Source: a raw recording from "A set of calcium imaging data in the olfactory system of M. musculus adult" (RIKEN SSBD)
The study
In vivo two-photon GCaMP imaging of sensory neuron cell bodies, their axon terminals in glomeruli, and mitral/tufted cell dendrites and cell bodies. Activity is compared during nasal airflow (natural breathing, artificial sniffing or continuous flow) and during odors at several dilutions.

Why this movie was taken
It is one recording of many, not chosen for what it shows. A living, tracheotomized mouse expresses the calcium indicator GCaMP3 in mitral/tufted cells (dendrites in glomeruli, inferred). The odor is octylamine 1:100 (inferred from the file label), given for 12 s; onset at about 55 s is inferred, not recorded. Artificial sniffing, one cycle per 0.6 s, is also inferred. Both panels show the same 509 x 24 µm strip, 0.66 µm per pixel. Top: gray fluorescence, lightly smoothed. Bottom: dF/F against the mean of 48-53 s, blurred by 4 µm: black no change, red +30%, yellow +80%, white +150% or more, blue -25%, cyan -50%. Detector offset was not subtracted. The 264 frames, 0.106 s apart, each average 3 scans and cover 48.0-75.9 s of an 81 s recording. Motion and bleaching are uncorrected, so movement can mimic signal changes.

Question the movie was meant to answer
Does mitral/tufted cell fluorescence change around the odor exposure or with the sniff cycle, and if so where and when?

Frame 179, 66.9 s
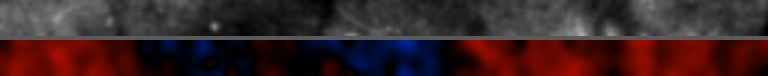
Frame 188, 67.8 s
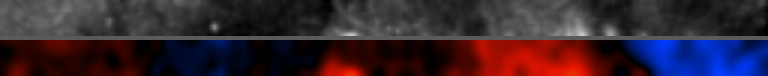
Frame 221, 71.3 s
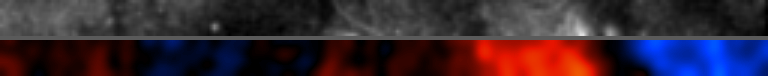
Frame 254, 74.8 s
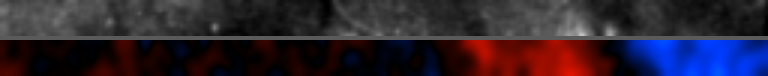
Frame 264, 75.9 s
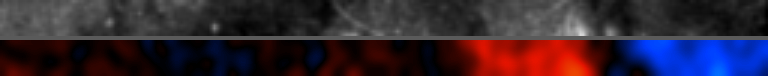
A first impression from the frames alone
Two glomeruli that share one rhythm take opposite after-states once odor ends. Both patches pulse in step before and during odor. After about 67 s the neighbor stays 12-36% above reference and keeps pulsing, while the bursting end stays about 20% below without a pulse. The pulsing neighbor suggests that airflow continued, so loss of the pacemaker is unlikely to explain the silent patch. The split probably reflects receptor-specific or glomerulus-specific after-effects. Inhibition of the end patch by its active neighbor is possible, but the end patch does not recover as the neighbor wanes near 74-75 s.

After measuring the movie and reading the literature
After odor, one glomerulus silences, its neighbor pulses
In four repeats in one field, two neighboring patches of a mouse's smell-processing brain area pulsed together with each artificial sniff, but after 12 seconds of one smell the first dimmed and lost about nine tenths or more of its pulse for the remaining 8 seconds filmed, while the second stayed above its resting level and kept pulsing, later in each sniff.

Not testable first: the cause. Airflow, odor concentration and sensory axons were not recorded, and no blank, other odor or other field was offered.

Seen, 4 of 4 trials of one field: two neighboring mitral/tufted patches (identity inferred) pulse together with the presumed artificial sniff, and octylamine excites both. After the inferred 12 s exposure they part. The end patch, E, falls below every pre-odor sample and stays there to the end of the excerpt. The neighbor, D, dips, then rises to +0.08 to +0.25 and pulses in 8 of 8 post-odor windows. The first reader's observation stands, with two corrections. E is not proved pulse-free: three of eight short windows show a faint pulse above the noise threshold, and in trial 3 it follows D (r 0.63). Its upper bound is 4-7% of the earlier pulse over the period and 11% in the worst short window. And D does not simply continue: between about 69 and 74 s its peak moves 84-127 degrees later, while C moves 5-42 degrees the other way.

Could processing make this? Averaging three scans leaves about six samples per cycle, enough for a 0.2 s shift, though fast signals could be aliased. The excerpt ends at 75.9 of 81 s, so recovery is unseen. The uncorrected offset and color scale distort size but cannot send adjacent patches in opposite directions. Lateral movement is 0.2 um or less. A narrow strip samples each patch in one plane.

Mechanism is inferred. Continued airflow is well supported by D and less firmly by C, whose small pulse may include scattered light. A changed flow waveform remains possible. D's post-odor rise is unlikely to silence E, because E crosses zero before D reaches its minimum, 4/4. But D starts to rise before E has finished falling, and D was active during odor, so inhibition is not excluded. I favor loss of airflow-evoked sensory drive to E, about 50%. Wider or intrinsic bulbar suppression is the main rival, about 30%. E's strong pulsing until odor ends counts against simple fatigue. Residual octylamine may sustain D. Thus 'receptor-specific' is untested.

The nearest paper opened, PMC4585128, attributes glomerular habituation after prolonged odor to peripheral adaptation. Off-responses and unequal airflow responses are also known. I did not find the pairing seen here, but the probable source, Iwata and colleagues 2017, was unreadable and may plot it. It is a repeatable new case of a known kind. Imaging sensory axons of both glomeruli with airflow and odor recorded would decide.

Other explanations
1. Cyclic airflow stopped (about 5%). Against: D pulses at the sniff rate in 8/8 post-odor windows, C in 8/8. Caveats: the rhythm is inferred to be the sniff. C is a weak second witness: its pulse is only 2-5% of F0, and a field-wide pulse of about 1% is seen in gap tissue B, so part may be scattered light or neuropil. A changed flow strength or waveform at valve closure is NOT excluded (about 15%) and could also shift D's phase.
2. Inhibition of E by D (about 10%). Against: in unsmoothed traces E has crossed zero 0.3-0.4 s before D reaches its minimum and starts to rise, 4/4; trial 1 has the weakest D and lowest E. For, or at least not against: D is already active during odor; D's minimum precedes the END of E's fall in 4/4, so my earlier statement that E had finished falling first was wrong; indicator decay blurs timing.
3. Wider bulbar inhibition or intrinsic post-burst suppression in E (about 30%). For: only outputs imaged; abrupt reversal. Against: no measurement here; reduced glutamate input usually accompanies suppression.
4. Release of D and C by E's silence, a contribution to D only (about 10%). E's half-fall precedes D's minimum and C's half-rise, 4/4, but washout predicts the same order.
5. Residual octylamine drives D, compatible with the main explanation (about 45% as a contribution). For: slow odor clearance is reported; D's elevation rises with trial number (n=4). Against: D first dips; E, also excited by the odor, shows no residual drive.
6. Movement, focus, bleaching or display as the whole effect (<3%): a check.

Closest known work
Nearest opened: PMC4585128 (passages). Same: glomerular after-effect of prolonged odor, assigned to peripheral adaptation. Different: tested with odor pulses after 30 s odor, wide-field; not ongoing airflow pulses.
PMC8059884 (opened, passages): suppressed mitral/tufted signals with reduced glutamate; passages read do not track air-driven pulses after offset.
PMC4219419 (opened, passages): occasional mitral-cell off-responses, none in almost 1000 tufted-odor pairs; no sniff phase.
PMC6597857 (opened, passages): artificial inhalation, uncommon clean-air responses, small transients from odor residue.
PMC13116878 (opened, passages): airflow responses differ among glomeruli.
PMC3578271 (opened, passages): off-responses in juxtaglomerular cells.
PMC7335155, PMC5719977, PMC3610170 (opened, passages): nothing matching in the passages read.
Iwata 2017: not opened.
Left as possibly new: in one field, near-loss of the air pulse in one patch beside raised, phase-delayed pulsing in its neighbor.

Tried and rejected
Motion, repeated frames, loss of E's structure: rejected as cause. Depth focus can only be judged from structure.
Hidden E pulse: first test injected at one phase only, recovering 0.0058 of 0.006 in the main movie but 0.0039 in trial 3. Replaced by upper bounds for all trials. The 12-phase injection is not informative where the observed E pulse already exceeds threshold (trial 3 early, 2%).
The apparent 1.60-1.62 Hz post-odor rate of D as an independent oscillator: not favored, because sliding phase mostly moves to a new level; not ruled out in 7 s.
Absolute phases change 40-50 degrees between distant windows when the assumed rate changes by 0.012 Hz, so shifts against pre-odor are not claimed, only p1-p2 and D relative to C.
D offset by a single half-change threshold failed because D dips then rises; replaced in checks.
Gap pixels next to D correlate with D in trials 2 and main, late (r 0.47 and 0.38), so some light or neuropil spread from D exists. E's late correlations with D are not significant (p 0.05-0.52) and differ in sign.

